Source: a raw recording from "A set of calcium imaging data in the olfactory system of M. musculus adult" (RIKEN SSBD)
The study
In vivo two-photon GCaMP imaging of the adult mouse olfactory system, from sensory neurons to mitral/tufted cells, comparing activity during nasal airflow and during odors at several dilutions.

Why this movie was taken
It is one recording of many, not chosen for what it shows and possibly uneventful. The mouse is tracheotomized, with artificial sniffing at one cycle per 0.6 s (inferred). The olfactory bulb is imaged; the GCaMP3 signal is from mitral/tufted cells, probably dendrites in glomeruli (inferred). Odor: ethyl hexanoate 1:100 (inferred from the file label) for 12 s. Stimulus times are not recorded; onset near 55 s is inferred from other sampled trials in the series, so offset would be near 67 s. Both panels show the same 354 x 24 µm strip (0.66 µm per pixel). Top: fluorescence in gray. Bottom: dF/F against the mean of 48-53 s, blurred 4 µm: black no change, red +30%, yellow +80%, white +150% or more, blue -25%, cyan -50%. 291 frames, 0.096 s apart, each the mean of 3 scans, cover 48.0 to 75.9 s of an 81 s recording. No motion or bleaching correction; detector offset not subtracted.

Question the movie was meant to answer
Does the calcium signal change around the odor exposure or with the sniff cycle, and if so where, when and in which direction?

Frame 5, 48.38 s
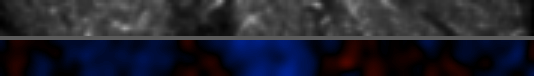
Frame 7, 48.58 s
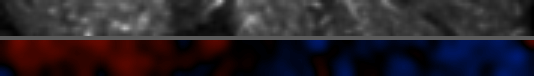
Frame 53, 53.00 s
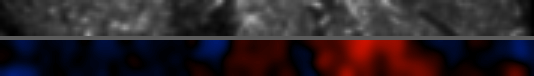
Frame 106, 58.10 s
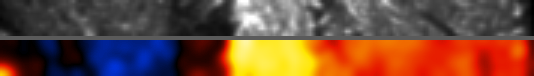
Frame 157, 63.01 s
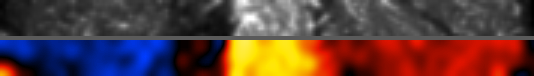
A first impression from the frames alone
The earliest responder shuts off within about 2 s and goes below baseline while the odor continues. Seen: the left patch fires first (54.83 s), reaches about +110% by 55.5 s, halves by about 56.3 s and is 10-20% low by 60 s. The middle patch stays at roughly +40 to +105% over the same seconds. A burst followed by net suppression at a saturating dose is the pattern expected of a high-affinity receptor type. Inference: the candidates are depolarization block or adaptation of sensory neurons, presynaptic GABA-B/D2 inhibition, or postsynaptic inhibition. The notes report that other trials of this strip repeat it.

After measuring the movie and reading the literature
First-responding patch bursts, then dims during odor
In four of four trials in one mouse, the patch of olfactory bulb tissue whose calcium rises first when a strong fruity odor arrives peaks once, drops below its resting level about 2.4 seconds later and stays low while the odor continues, whereas the patch beside it stays elevated and follows every sniff.

What could not be tested comes first. Only one dose of one odor, in one strip of one mouse, was available, with no measure of sensory input or inhibition. The high-affinity and saturation idea therefore has no direct test, and everything below concerns one patch in four trials.

What is seen is solid. In 4 of 4 trials the left patch responds first, ahead of the middle patch by 0.07-0.11 s and of the right ones by 0.20-0.34 s. It peaks at +108 to +112%, halves 1.40-1.55 s after onset and crosses baseline at 2.36-2.48 s. It is below baseline in every frame from 58 to 64 s, averaging -13 to -15% over 60-64 s. The middle patch stays above +23% over 60-66 s. The right-hand regions adapt too, to +5 to +17% by 64-67 s, and one of them briefly touches or passes zero in 2 of 4 trials. Clipping, shifts, bleaching, blur and scan averaging do not explain a fall confined to one patch; without a reference dye a depth change is unlikely but not excluded.

Two features were missed by the first reader. Sniff-locked calcium in the left patch shrinks to 0.014-0.018 and regrows 2.8-3.6-fold before the odor ends, in 4 of 4 trials and also in the gray panel. At odor offset the patch falls further, to about -18%, and its rhythm nearly vanishes for about 5 s before an overshoot. The undershoot and loss of rhythm after offset are shared in part with other regions.

By inference, I favor adaptation of sensory drive, at about 50%. Partial regrowth and the absence of release at offset fit it, and published receptor-neuron and glutamate recordings show the same tendency at high dose. Three results hold me back. The patch's phase lead, which I first took as recovering odor drive, is also present with no odor at 73-76 s. Terminal calcium is usually tonic. Suppression is more frequent in calcium than in glutamate under anesthesia. Feedback or lateral inhibition therefore remain possible.

The nearest paper I opened is PMC8059884: strong doses of esters make the glutamate drive adapt, most in the most sensitive glomerulus. Suppression after odor is also published (PMC13066794). What may be left as new is the sniff rhythm regrowing while the patch is still below baseline. It is a small effect in one patch. The likely source paper could not be read, and the file label suggests it uses these trials.

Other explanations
1. Feedback inhibition inside the glomerulus or onto its terminals (GABA-B/D2), triggered by the burst: about 27%. For: graded decay (tau 0.73-0.85 s); a two-color study found output adapting across pulses with stable input (PMC8474650). Against: M, with an equal or larger calcium rise, is not shut down, though inhibition may differ between glomeruli. Untested.

2. Lateral inhibition from the other patches: about 15%. For: L turns down as M and R reach their peaks; PMC11908152 ties suppression at high dose to interglomerular inhibition. Against: L falls further at offset in 4 of 4 trials, although inhibition that outlasts the odor would do the same; PMC11908152 says its effect is not rapid adaptation; PMC12236928 finds early glomeruli suppressing late ones, the reverse order.

3. Complete depolarization block of sensory neurons: a special case of the best explanation, not separable. For: late overshoot in 4 of 4 trials could reflect slow clearance. Against a complete block: sniff-locked calcium regrows during odor.

4. Depth change, motion, bleaching or display: about 3%. Against: same result in 4 of 4 trials and in the gray panel, small shifts where measured, later overshoot. A depth change is not strictly excluded without a reference dye.

5. Pooling of two glomeruli in L: the right third goes lower (fitted floor about -0.20 against -0.10), but all thirds burst and collapse together, so pooling does not create the result.

The remaining 5% or so is for causes not listed.

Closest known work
NEAREST: PMC8059884 (opened). Same: glutamate drive to mitral/tufted dendrites, artificial inhalation, esters, sniff-locked responses becoming strongly adapting at high dose, the most sensitive glomerulus adapting more (Fig. 5E legend, awake). It also counts biphasic responses (3.5% of significant pairs). Differs: glutamate sensor for the dose series, 2-4 s odor; the passages I read do not describe a sniff rhythm regrowing during a below-baseline phase.

PMC8369031 (opened): review; strong odor reduces receptor neurons to a few spikes at onset; terminal calcium usually tonic. Input, not output.

PMC11908152 (opened): sensitive mitral/tufted glomeruli respond less at high dose; explicitly not rapid adaptation.

PMC8474650 (opened): output adapts across repeated pulses while input is stable. Across pulses, not within one.

PMC4585128 (opened): habituation after 30 s of odor, attributed to the periphery. It cites Lecoq et al. 2009 on fast peripheral adaptation in rats, which could not be opened.

PMC13066794 (opened): mouse mitral/tufted glomeruli active during odor are suppressed after it, and rebound after suppression. Covers the after-odor part here.

PMC5890244 (opened): best ligand gives an early excitatory transient, then diversity; first sniff only.

PMC4672005 (opened): sniff-locked responses change abruptly after the first sniff.

PMC12236928 (opened): early glomeruli suppress later ones.

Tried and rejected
- Clipping, motion, bleaching, bleed-through.
- Color-map error: the gray panel gives the same regrowth and phase.
- Raw-data handling: averaging three scans and the 4 um blur can soften onsets and shrink sniff peaks, but act equally on all patches and cannot turn one negative for about 10 s. Unsubtracted detector offset makes the percentages too small, not false. Baseline is 48-53 s only and the film stops at 75.9 s of 81 s, so slow drift before and full recovery after are unseen. Onset leads over M are about one frame.
- Phase lead as evidence for recovering odor drive: rejected, because it is also present after the odor.
- Post-offset loss of rhythm as a feature of L alone: rejected, R2 shows it too.
- Abrupt stop with passive decay: not supported, L's tau is about twice M's post-offset tau, but start amplitudes differ.
- R1/R2 offset fits were poor and are not used.
- Dose or odor comparison: no movies. Two final searches failed because none were left.

